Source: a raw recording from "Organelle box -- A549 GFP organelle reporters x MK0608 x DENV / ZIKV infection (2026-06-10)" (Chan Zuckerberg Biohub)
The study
Live human A549 lung adenocarcinoma cells carry a GFP organelle marker and an mCherry virus reporter. Wells are uninfected or infected with dengue or Zika virus, and receive MK-0608, which blocks viral genome replication, or its solvent DMSO. The collection allows organelles and reporters to be compared across these conditions.

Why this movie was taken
It is one field of the dengue-infected, DMSO (no drug) well C2; fields of one well may overlap and are not independent replicates. Top left: TOMM20-GFP, mitochondrial outer membrane. Top right: label-free phase, one plane. Bottom left: mCherry pAL40, the dengue infection sensor; from general knowledge, such sensors are anchored in the endoplasmic reticulum and are designed to enter the nucleus once cut by the viral protease. Bottom right: merge, GFP green, mCherry magenta. Spinning-disk confocal; only 4 frames, at 0, 6, 12 and 18 h after the first. Filming began a few hours after virus was added; exact delay and dose are not given. Scale 0.352 µm per pixel. GFP is a maximum projection that may miss part of the cells' depth. Contrast is fixed, gamma 0.7, and bright parts can saturate; bleaching, drift and focus are uncorrected. Cells can move, divide or detach unseen between frames.

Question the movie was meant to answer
Over 18 h in a dengue-infected, undrugged well, do the sensor's location, the mitochondria or the cells change, and if so when and in which cells?

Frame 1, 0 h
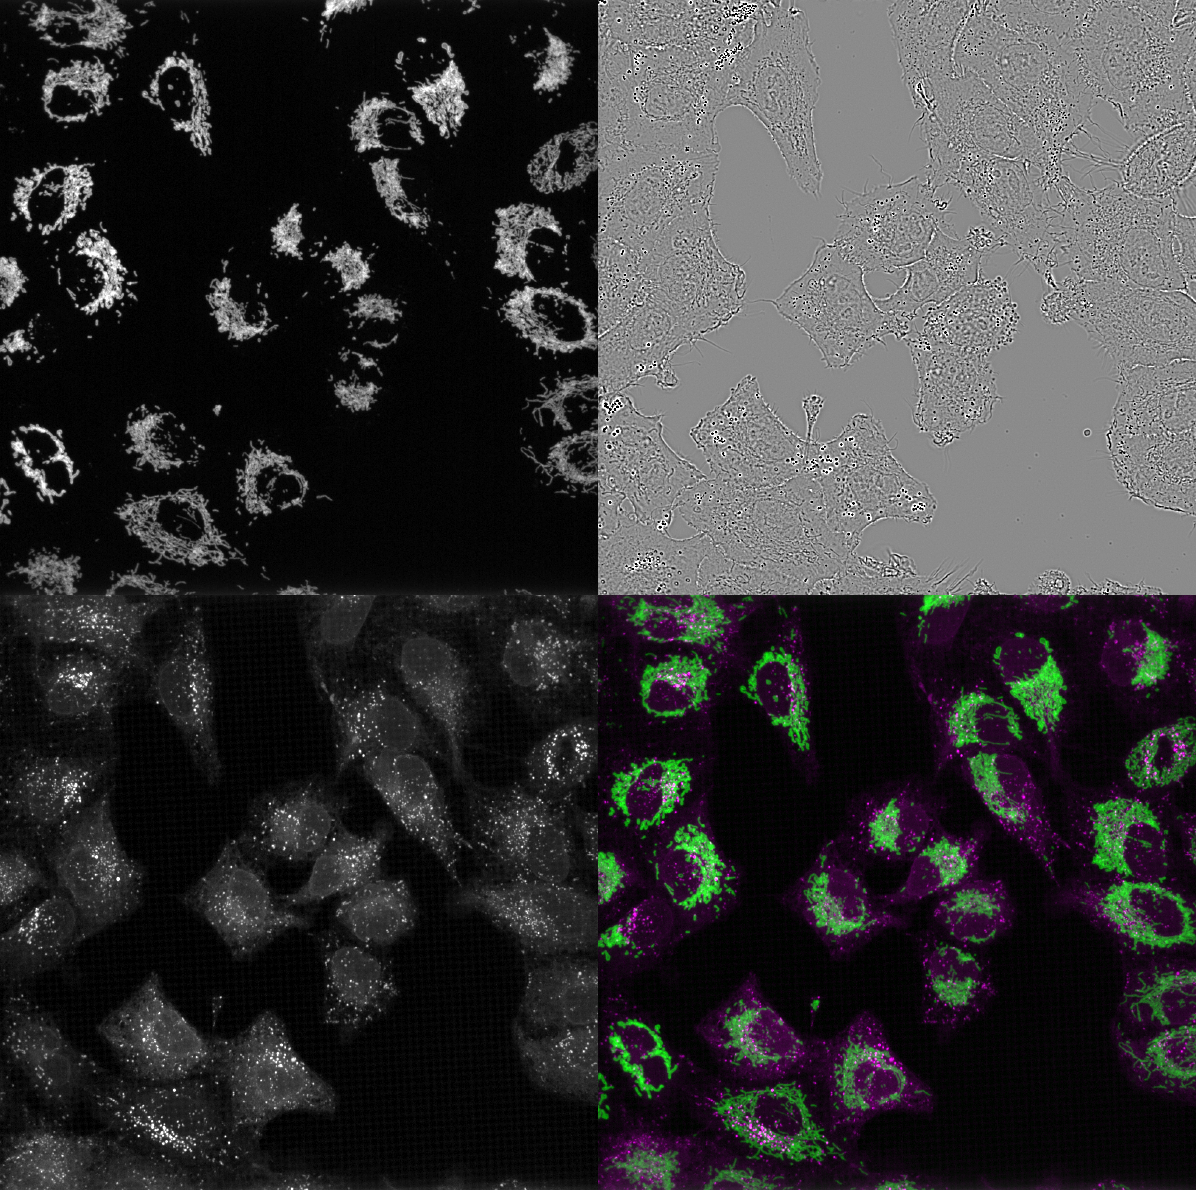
These A549 cells are the possible hosts of a virus that replicates on their endoplasmic reticulum. Dengue RNA is translated there into one polyprotein, which host proteases and the viral NS2B-NS3 protease cut into working parts. The pAL40 sensor is thought to be held on the same membranes until that protease frees its mCherry to enter the nucleus, so nuclear accumulation would report viral protein production cell by cell. TOMM20-GFP outlines the mitochondria, which supply ATP and host MAVS antiviral signalling; in other studies dengue has been reported to elongate or to fragment them. With only DMSO present, replication is free to proceed.

At this first time point, the cells look healthy: nearly all are spread and attached in loose islands, with thin edges and fine processes. One cell has drawn up on retraction fibres, with its mitochondria and sensor puncta surrounding a narrow clear band, probably a metaphase plate, so the population is already cycling. The other cells' mitochondria crowd around the nucleus, as threads in some and as shorter, denser pieces or a one-sided cap in others, so variety exists before any visible sensor response. The sensor is spread dimly through the cytoplasm and concentrated in puncta, probably lysosomes or sensor aggregates. Many nuclei carry a faint, even signal, usually at or below the cytoplasmic level and sometimes slightly above it, but none stands out strongly. Uninfected wells show faint nuclear signal too, so most of it is probably background; early cleavage in a few cells cannot be excluded.

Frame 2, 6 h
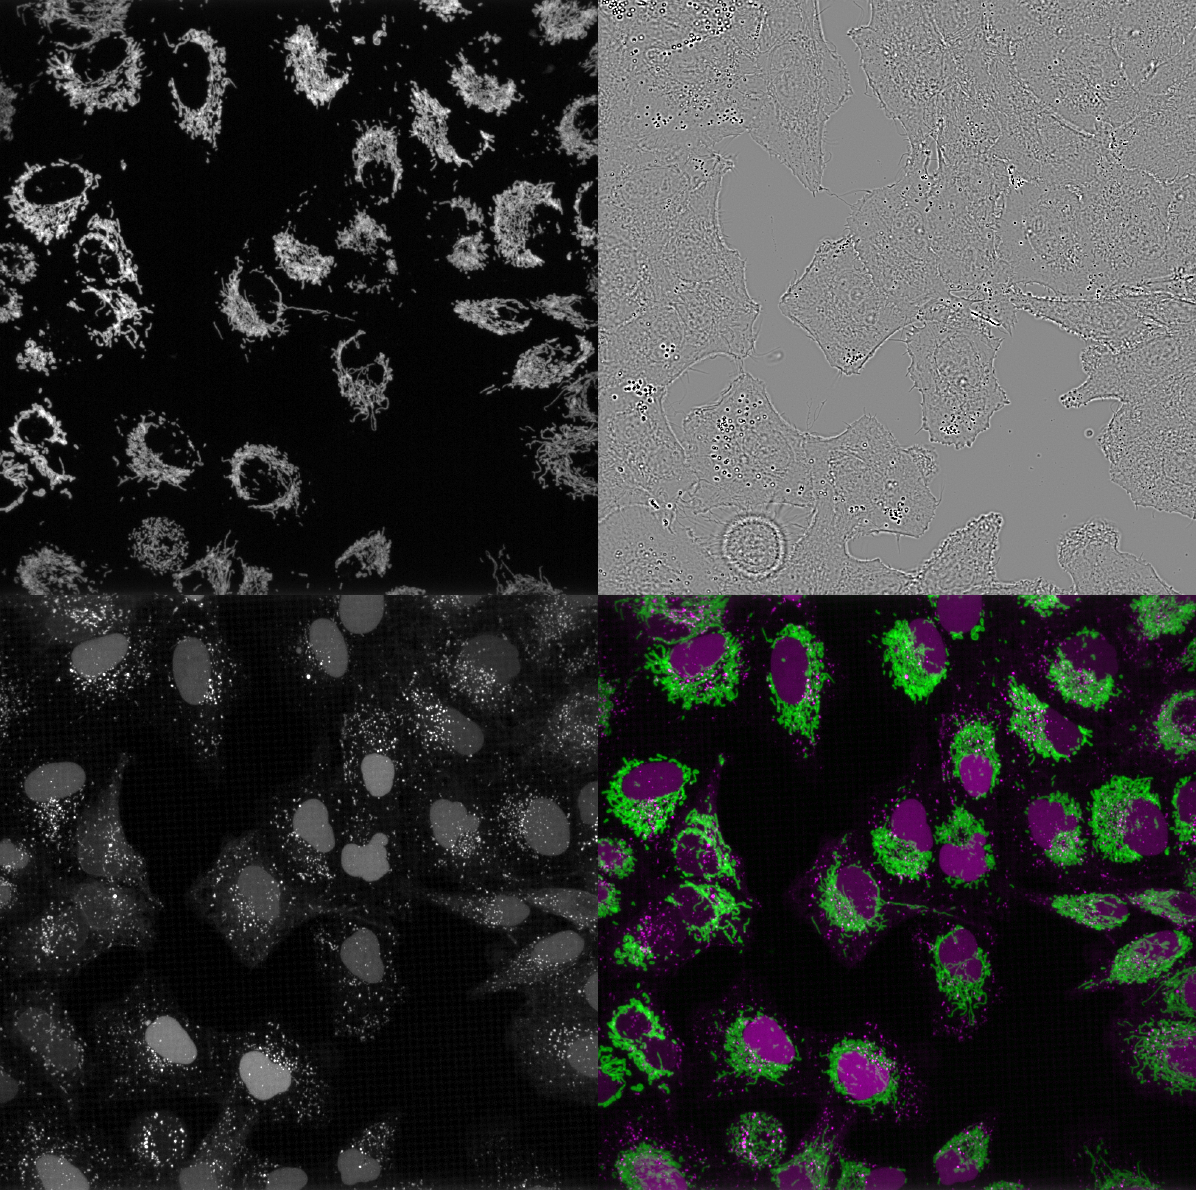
Between 0 and 6 h, most cells, roughly three quarters, move the sensor's mCherry into their nuclei, as expected if dengue has made enough NS2B-NS3 protease to cut it from the ER. In the two neighbouring cells of the lower island, which can be matched across the interval, the nuclei become about three times brighter while the diffuse cytoplasmic signal falls severalfold and the mCherry in each cell's area stays nearly constant. That favours relocation over simply making more reporter. The puncta stay outside the nucleus, so that pool is probably inaccessible to the protease.

Uninfected wells, with or without MK-0608, show no such nuclear filling. Two infected fields given MK-0608 show little by this time, so early filling depends on infection and probably on genome replication. The response is uneven: a few cells at the left keep dim nuclei, perhaps because they are uninfected or began replication later.

Mitochondria remain mostly threadlike, perinuclear networks, with no shared fragmentation or collapse, and most cells stay spread and attached. One responding cell near the centre already has a lobed nucleus. One cell at the bottom has rounded, with short mitochondria scattered throughout and no distinct sensor-filled nucleus; it is probably in mitosis, though early death is possible.

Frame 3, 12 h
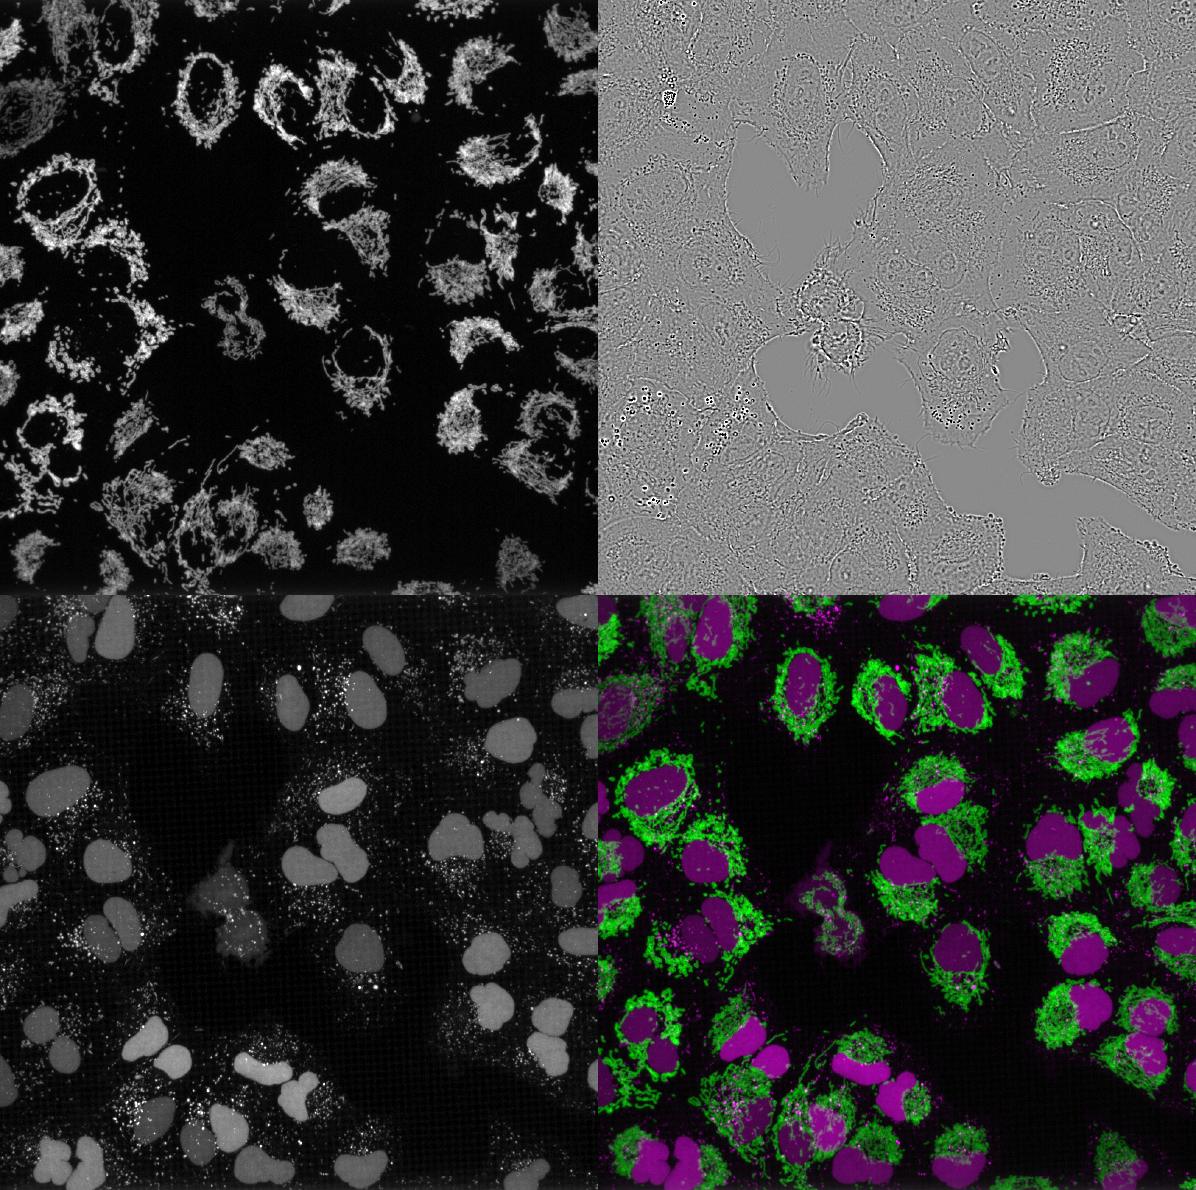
Between 6 and 12 h the sensor response spreads to nearly every cell and deepens: nuclei fill with mCherry while diffuse cytoplasmic signal fades, and the typical nucleus becomes about half as bright again. The dim cells at the left now join in, which favours delayed protease activity over lack of infection. Virus-independent cleavage is unlikely, because uninfected wells still show no filled nuclei; in infected fields given MK-0608 the response is only now becoming widespread and is weaker.

The cells are still dividing. The two brightest cells of the lower island have apparently each become a pair of bright nuclei, together holding about 40% more mCherry than the parent nucleus, so a strong response does not block mitosis, and the cells probably keep making and cutting new sensor. The central cell has a waist between two lobes, each with mitochondria, probably cytokinesis; its sensor is diffuse, as expected if freed mCherry spilled out when the nuclear envelope opened. The rounded bottom cell is gone, and two equally dim nuclei flanked by bright puncta like its own lie at that spot, supporting mitosis over death.

More nuclei are now indented or multilobed, often with mitochondria massed in the hollow. In A549 cells, Zika and West Nile replication vesicles gather on one side of the nucleus (PMC13288479); a similar mass here might press on the envelope, but faulty mitosis could also lobe nuclei. The mitochondria often sit to one side, as they also do in uninfected cells, and remain threadlike in most.

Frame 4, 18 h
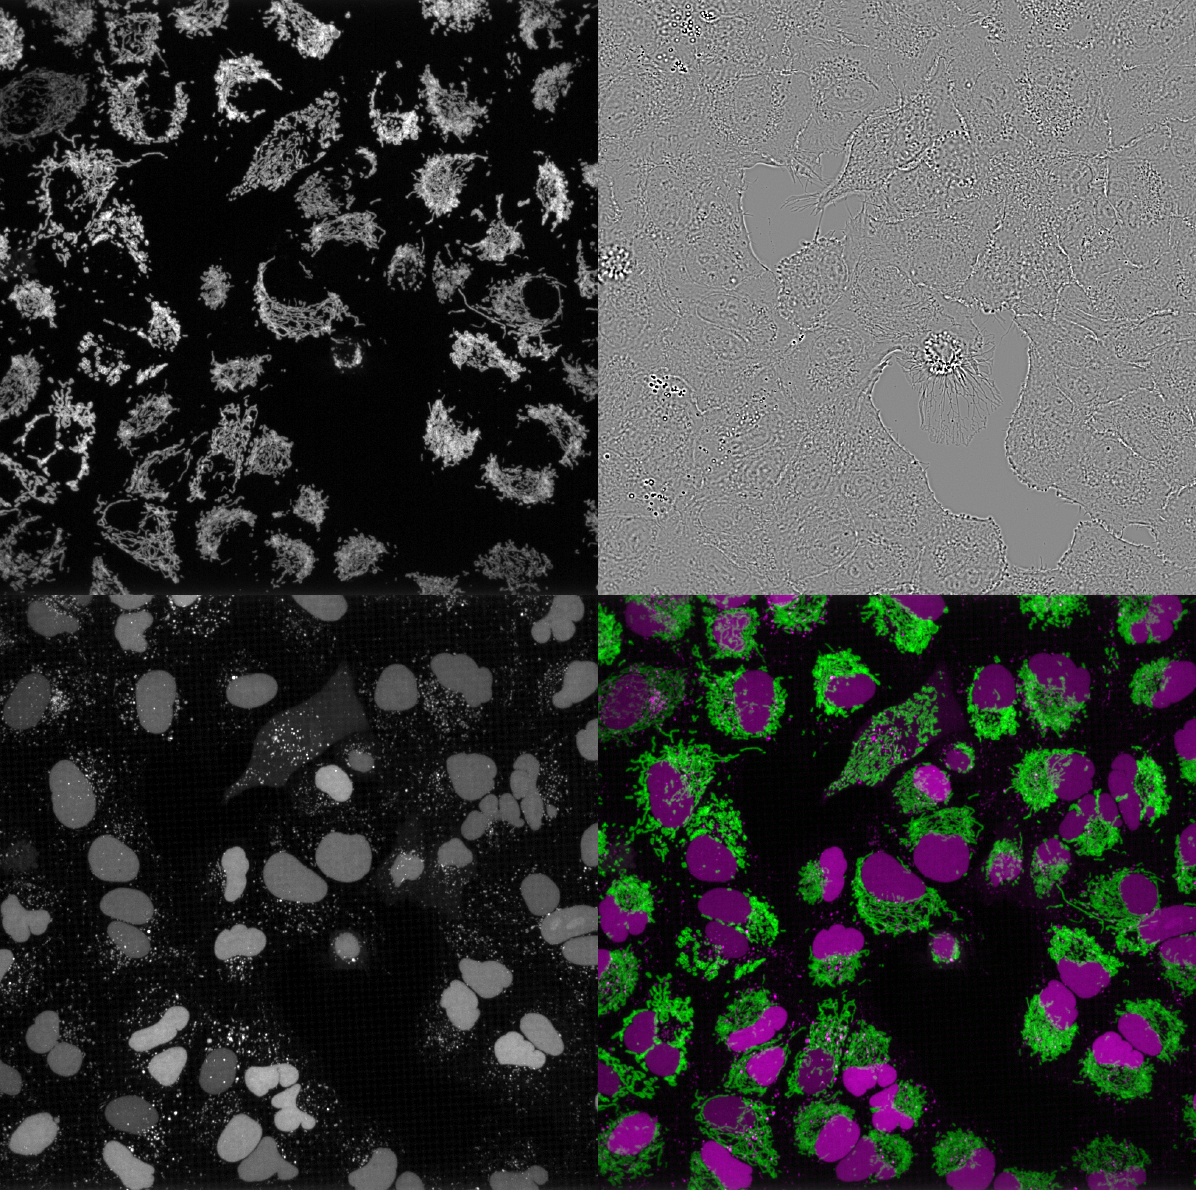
Between 12 and 18 h the sensor response slows: nearly every nucleus already holds mCherry, and the typical nucleus gains only about 15%, against about 50% in the previous interval. Little diffuse cytoplasmic sensor remains to be cut, so the small gain may reflect newly made sensor. Uninfected wells still show no filled nuclei, whereas infected fields given MK-0608 now respond in most cells, so the drug appears to delay the response rather than abolish it.

Where the central cell was dividing, two neighbouring cells now have bright nuclei, probably its daughters. That supports cytokinesis and mCherry re-import once nuclear envelopes reformed. Both nuclei are mildly lobed, so faulty mitosis remains as plausible as viral membranes. Elsewhere, two adjacent cells with small nuclei and a lingering cytoplasmic haze are probably another newly divided pair still re-importing sensor.

One elongated cell near the top centre has diffuse sensor and no distinct nucleus, its mitochondria spread through the body. A sensor-filled nucleus lay at about that place before, and the diffuse mCherry totals roughly as much as that nucleus held, so it is probably entering mitosis or has a leaky nuclear envelope; an uncut sensor cannot be excluded from evenness alone.

The spread cell beside the lower gap has apparently shrunk into a granular ball with retraction fibres, sparse mitochondria and a sensor-filled nucleus less than a third of its former area. Because mCherry stays nuclear, death seems likelier than mitosis, though early mitosis is possible. A second granular ball at the left edge has no clear nucleus or mitochondrial threads and is probably a dead cell. Most other cells remain attached with threadlike, often one-sided mitochondria, so the sensor response has not brought general mitochondrial collapse.

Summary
Dengue makes its proteins on the ER, where the NS2B-NS3 protease is expected to cut the sensor and free mCherry to enter the nucleus. At 0 h, the sensor was mostly diffuse and punctate in the cytoplasm, with only faint nuclear signal like that of uninfected wells. By 6 h, most nuclei had filled while the cytoplasm dimmed; in two matched cells total mCherry barely changed, which indicates relocation. A few cells on the left lagged but had joined by 12 h. Nuclear signal rose about half again between 6 and 12 h and only about 15% more by 18 h. In other cells, an ER-anchored dengue reporter began to enter nuclei about 8 h after infection and kept rising (PMC9640912). Puncta persisted outside the nucleus, probably as a lysosomal or aggregated pool that the protease cannot reach.

The cells kept dividing: one was probably in metaphase at 0 h, bright nuclei apparently became pairs by 12 h, and a central cell caught in cytokinesis gave two probable daughters by 18 h. Cells filled much of the open space, and lobed nuclei, first seen in a responding cell at 6 h, were common at 12 and 18 h. Mitochondria often gathered on one side of the nucleus but stayed mostly threadlike. By 18 h one cell had shrunk and was probably dying, and another granular ball was probably already dead.

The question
The movie answers much of it. Sensor location clearly changes: most cells respond between 0 and 6 h, the left-hand laggards between 6 and 12 h, and little is added by 18 h. Neither of two uninfected fields, one per drug condition, shows filled nuclei at any time, so the response depends on infection. Two infected fields given MK-0608 show little at 6 h and respond in most cells by 18 h, consistent with a delay when genome replication is hindered, but not with a complete block. Mitochondria show no shared fragmentation or collapse; their one-sided placement was already present at 0 h and is common in uninfected cells. Cells multiply, many nuclei look lobed at 12 and 18 h, and one or two cells probably die by 18 h; this field does not show that dengue causes the lobing or deaths. The 6 h gaps hide exact onset and make many cell matches uncertain. Viral antigen staining and replicate wells would strengthen the link to viral protein.

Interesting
1. Several nuclei are lobed or clustered at 12 and 18 h, including a group near the right edge, and lobed nuclei also appear among responding cells in another field of this well and in MK-0608 fields. Viral membranes pressing on the envelope or faulty mitosis could explain this. The shapes are clear, the cause uncertain; nuclei are too faint in uninfected wells for a fair comparison. Frequent imaging with DNA and lamin markers, plus NS3 staining, would separate them.

2. Late responders on the left include a cell with unusually thick, coarse mitochondria at every time. It appears to have two nuclei, still unfilled at 6 h but near the field's typical brightness at 12 and 18 h, so it lagged rather than failed to respond. It may have been infected later or started replication slowly. My confidence is low, from one cell; quantify viral RNA, total mCherry and mitochondrial shape per cell.

3. Refractile droplets, abundant at 0 h, seem sparser by 12 and 18 h, though clusters remain in some left-hand cells. If they are lipid droplets, cells may be consuming them, as dengue-induced lipophagy does in other studies (PMC3185800). The controls do not settle this: droplet-like contrast holds steady in an uninfected DMSO field but also falls late in an uninfected MK-0608 field, so focus or cell spreading may contribute. A lipid dye with z-stacks, with and without infection or lipophagy inhibitors, would test it.

